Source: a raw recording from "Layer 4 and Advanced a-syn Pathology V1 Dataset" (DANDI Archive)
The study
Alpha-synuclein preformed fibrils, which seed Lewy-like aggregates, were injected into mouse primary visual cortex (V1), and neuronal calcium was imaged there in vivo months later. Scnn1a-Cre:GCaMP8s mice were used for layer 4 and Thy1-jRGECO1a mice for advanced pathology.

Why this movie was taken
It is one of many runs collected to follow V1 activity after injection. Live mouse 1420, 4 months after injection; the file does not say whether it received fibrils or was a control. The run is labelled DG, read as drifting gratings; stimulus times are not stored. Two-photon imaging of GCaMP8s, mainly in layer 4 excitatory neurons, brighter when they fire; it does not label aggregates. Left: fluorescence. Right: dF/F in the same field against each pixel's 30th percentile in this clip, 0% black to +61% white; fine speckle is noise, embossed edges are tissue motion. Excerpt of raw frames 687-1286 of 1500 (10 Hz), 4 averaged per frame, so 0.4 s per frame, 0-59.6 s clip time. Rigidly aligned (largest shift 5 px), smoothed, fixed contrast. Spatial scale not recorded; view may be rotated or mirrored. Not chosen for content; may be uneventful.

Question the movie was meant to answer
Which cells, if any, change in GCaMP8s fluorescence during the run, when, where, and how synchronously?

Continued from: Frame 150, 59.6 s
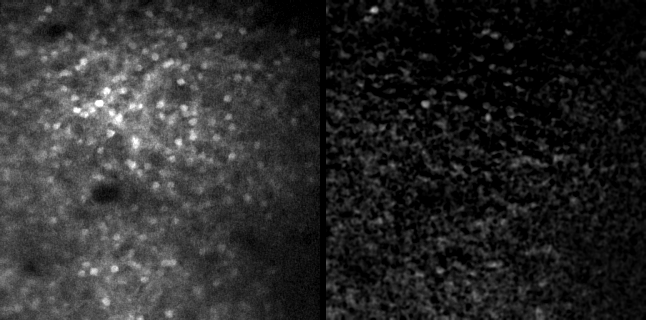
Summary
Layer 4 excitatory neurons relay thalamic visual input. Their spikes admit calcium, which brightens GCaMP8s until it is cleared, so fluorescence follows firing indirectly. Over the minute, activity stayed sparse and passed between changing, scattered neurons. Two edge cells were raised at 0.0 s and for several seconds after. Two distant somata were bright together at 19.2 s, three neurons overlapped with staggered onsets at 22.0 to 22.8 s, and three more, again staggered, were bright together at 31.2 s. From 25.6 to 28.8 s almost no soma was raised. A few cells lit up almost together at 40.0 s, and most cells stood out at 42.4 s and from 54.0 to 56.8 s, before fading at different times; one stayed raised from 40.0 to about 47 s. A final broad rise at 58.8 s collapsed by 59.2 s. Diffuse signal waxed and waned throughout, lowest at 5.6 and 16.8 s and highest at 40.4 s. The dark, probably vascular gap followed it by nearly the same fraction, so neuropil activity with light spilling into the gap, out-of-focus light and field-wide brightness changes cannot be told apart.

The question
Partly answered. Individual neurons clearly change: compact somata rise 30 to 100% above their surroundings, as at 3.6, 30.8 and 54.8 s, and also stand out in raw fluorescence. They are scattered, most often in the densely labelled part, though some lie near the edges and elsewhere. Many transients last under a second, stronger events one to three seconds, and the longest about seven. Synchrony is limited: typically about 3 of 120 measured somata are raised at once, and at most 13 (42.4 s), usually with staggered peaks. The near-joint rise at 40.0 s and the wider ones at 42.4 and 54.0 s coincide with or follow depth shifts, so their synchrony is probably overstated. No regular stimulus-like rhythm is detectable in this clip. Without stimulus times, grating responses cannot be separated from spontaneous firing, and no fibril effect can be judged.

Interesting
1. Some neurons are active repeatedly. A soma at one edge is raised from 0.0 s to about 11.6 s with gaps and again from 58.8 s, and a densely labelled one from 40.0 to about 47 s and from 55.2 to 58.4 s. They could share a recurring preferred grating or be intrinsically excitable. Recurrence is fairly likely; its cause is unknown. Motion-corrected traces aligned to stimulus times would test this.

2. Three other grating runs, one from this mouse and two from other mice, show whole-field fluctuation near one cycle per 3.9 s, which two spontaneous runs do not. A common trial period is one explanation, but the rhythm was noticed after the fact and is not significant here. Stimulus logs and a calcium-independent red reference, with running and pupil recording, would show whether it is visual neuropil drive, stray screen light or something else.

3. Many bright somata show little dF/F. They could be quiet cells with much sensor, or neurons with high resting calcium; steady firing would also be hidden by the within-clip baseline. The observation is firm, its meaning unclear. Calcium-lifetime imaging, then matched staining for phosphorylated alpha-synuclein, could test for a link to pathology.

